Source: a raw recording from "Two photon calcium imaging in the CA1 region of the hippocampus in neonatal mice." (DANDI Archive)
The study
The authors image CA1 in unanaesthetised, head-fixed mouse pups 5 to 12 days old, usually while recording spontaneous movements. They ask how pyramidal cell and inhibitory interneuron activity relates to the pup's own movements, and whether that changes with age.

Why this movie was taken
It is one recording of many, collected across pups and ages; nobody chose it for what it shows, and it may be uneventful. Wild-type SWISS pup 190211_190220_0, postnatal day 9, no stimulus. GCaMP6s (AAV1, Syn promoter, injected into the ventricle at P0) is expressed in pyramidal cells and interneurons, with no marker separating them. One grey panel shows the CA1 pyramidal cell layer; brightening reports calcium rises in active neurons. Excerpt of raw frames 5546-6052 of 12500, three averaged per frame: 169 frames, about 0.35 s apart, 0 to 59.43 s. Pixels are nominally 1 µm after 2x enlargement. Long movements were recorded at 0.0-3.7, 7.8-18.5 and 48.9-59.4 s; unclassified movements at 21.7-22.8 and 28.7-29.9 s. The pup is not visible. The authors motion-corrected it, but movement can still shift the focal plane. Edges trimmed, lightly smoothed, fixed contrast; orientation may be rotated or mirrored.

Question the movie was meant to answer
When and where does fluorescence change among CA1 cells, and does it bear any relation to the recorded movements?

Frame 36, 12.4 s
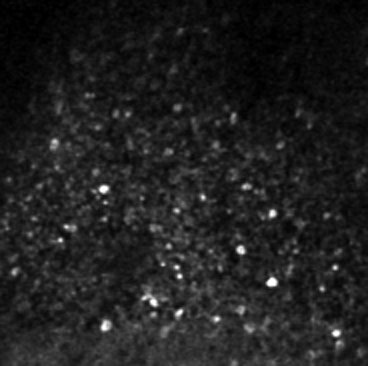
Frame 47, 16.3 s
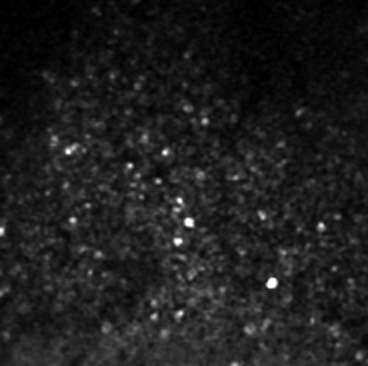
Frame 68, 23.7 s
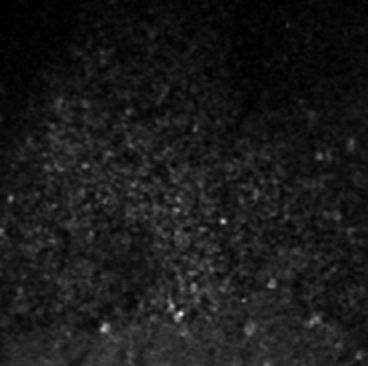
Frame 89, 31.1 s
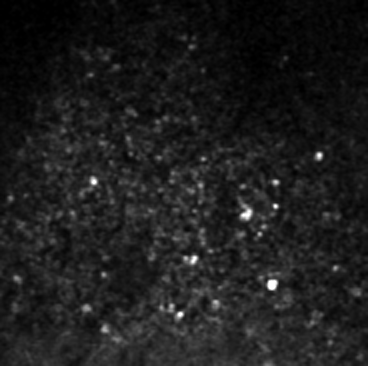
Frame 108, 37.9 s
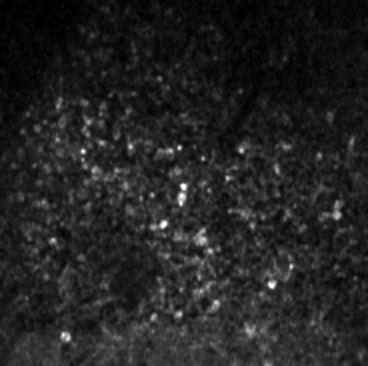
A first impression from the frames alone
Slow envelope: activity runs down during long movements and builds during rest. After the 10 s peak, the layer declines through the long movement to its quietest state near 24 s, about 5 s after that movement ends. It then climbs through successive swells, mostly outside recorded movement, to its maximum near 46 s. During the next long movement it runs down again to a lull near 57 s. Equal average counts in and out of movement (40 and 39) could hide this, because the running-down has a lag of several seconds. Established work reports that the link between self-motion and CA1 activity changes around the end of the first postnatal week as somatic inhibition matures. A P9 pup might therefore show delayed, accumulating suppression by movement and recovery at rest. This is inference from fewer than two full cycles; groups did fire near 12, 16 and 58-59 s during movement, and slow depth drift is an alternative.

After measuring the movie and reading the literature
Slow activity envelope, not shown to track movement
In this one-minute recording from a baby mouse, hippocampal activity fell during two long movements and grew in the rest between them, but the build-up at rest did not repeat and the same pup's other clip ran the opposite way, so accumulated movement is not shown to be the cause.

The decisive test could not be run: only one-minute excerpts were available, not all 12,500 frames. On these, the proposal that long movement progressively runs CA1 activity down and rest restores it is not supported.

At postnatal day 9 the hippocampus is at a turning point: before it, the pup's own movements excite CA1; after it, they quieten it. The slow envelope is seen. Active area is moderate at 10-15 s, lowest near 24 s, climbs through swells near 26, 33, 39 and 46 s, then falls to a lull near 57 s. Individual cell bodies light up. Averaging three frames and indicator decay smooth it but cannot make changes over tens of seconds; it survives every threshold, and clipping is below 0.2% of pixels. Excerpting matters most: one minute holds under two cycles, so the order can arise by chance.

In this clip activity doubled when the 7.8 s movement began, and the last fall started about 3 s before movement. Movement history gives r of -0.51 and -0.56 at 10 and 20 s, with P = 0.15 and 0.065.

Over the four movies with long movements, 8 of 10 movements contain a fall, two of them nearly flat. This speaks for the first reader: mean slope P = 0.014, though one movement dominates it, and the median gives P = 0.25. The other half fails: activity built in only 3 of 7 rests and fell further after 5 of 6 movement ends. It rose at 7 of 9 onsets, so decay from a burst near onset could produce the falls (inference).

In the same pup's other clip, activity built up inside the first long movement, and history correlates positively at every time constant, detrended or not. Two other P9 pups show negative long-lag correlations, nominally significant in both. A P11 pup with one startle shows similar swells. The pooled slope contrast gives P = 0.089.

Focal plane may contribute to the last decline: by 57 s the streaks and resting image no longer match earlier ones, although the streak index does not follow the envelope (r = 0.13).

The best account is spontaneous swells, some near movement onset, in a suggestive order. The nearest paper, the source (PMC9363116), reports the onset-locked switch near P9 and a preference for immobility. Only slow accumulation would be new. "Not real" refers to that proposed link, not to the envelope. Cause, cell type and sleep-wake state are untested.

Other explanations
(a) Accumulating movement suppression with recovery at rest: about 0.07. For: main-movie sign, P9 age, 8 of 10 negative slopes in movement, negative long-tau correlations in two other P9 pups. Against: opposite sign in the same pup, onset rise in 7 of 9, build at rest in only 3 of 7, the last fall starting before movement. 
(b) Focal-plane change as main cause: about 0.12; likely a contributor to the last fall. For: dendrite-like streaks match an early template at about 0.9 near 4-7 s, about 0.3 near 10-14 s and 0.15 at 57 s; the lull image at 57 s correlates 0.59-0.65 with those at 6.7, 24 and 36 s, against 0.70-0.80 among those three. Against: streak index unrelated to activity overall (r = 0.13), lulls at 24 and 36 s share structure, individual cell bodies brighten. A two-proxy regression gave R2 0.83, which favours depth at face value, but the proxies contain neuropil calcium. 
(c) Sleep-wake or arousal fluctuation: about 0.08. No state record here, untested. 
(d) Bleaching: unlikely (about 0.01), since the maximum is at 46 s and the curve is non-monotonic.

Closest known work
Nearest: PMC9363116 (opened, passages), same dataset. Same: the sign of the movement-CA1 relation switches near P9 and activity shifts towards immobility. Differs: onset-locked over seconds, not accumulation over 10 s or more with recovery. Left as new would be only that slow accumulation, which is not supported here. 
PMC11489827 (opened, passages only): network events alternating with extended low activity in CA1 at P2-5 in slices. Same: spontaneous alternation; differs: age, preparation. 
PMC10217913 (search abstract only): movements trigger neonatal hippocampal early sharp waves through sensory feedback; opposite sign, fast. 
PMC11968106 (search abstract only): infraslow 0.01-0.03 Hz organisation of dentate activity in NREM sleep in mice; different region and state.

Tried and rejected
Not run: full 12,500-frame alignment; single-cell segmentation; separation of pyramidal cells from interneurons; sleep-wake state. Active area is a population proxy with a movie-specific threshold. 
Movement-history models at five time constants: not significant for long movements in the main movie, reversed in the same pup. Slope contrast: main P = 0.036, 15974702 P = 0.006, 15974690 P = 0.876, 15974685 P = 0.324, pooled P = 0.089; chosen post hoc. Event counts. Time-trend explanation of the long-tau correlation: rejected in the main movie. Two-proxy depth regression, R2 0.83: not interpretable. Saturation, repeated frames, lateral drift, bleaching: do not explain the envelope.

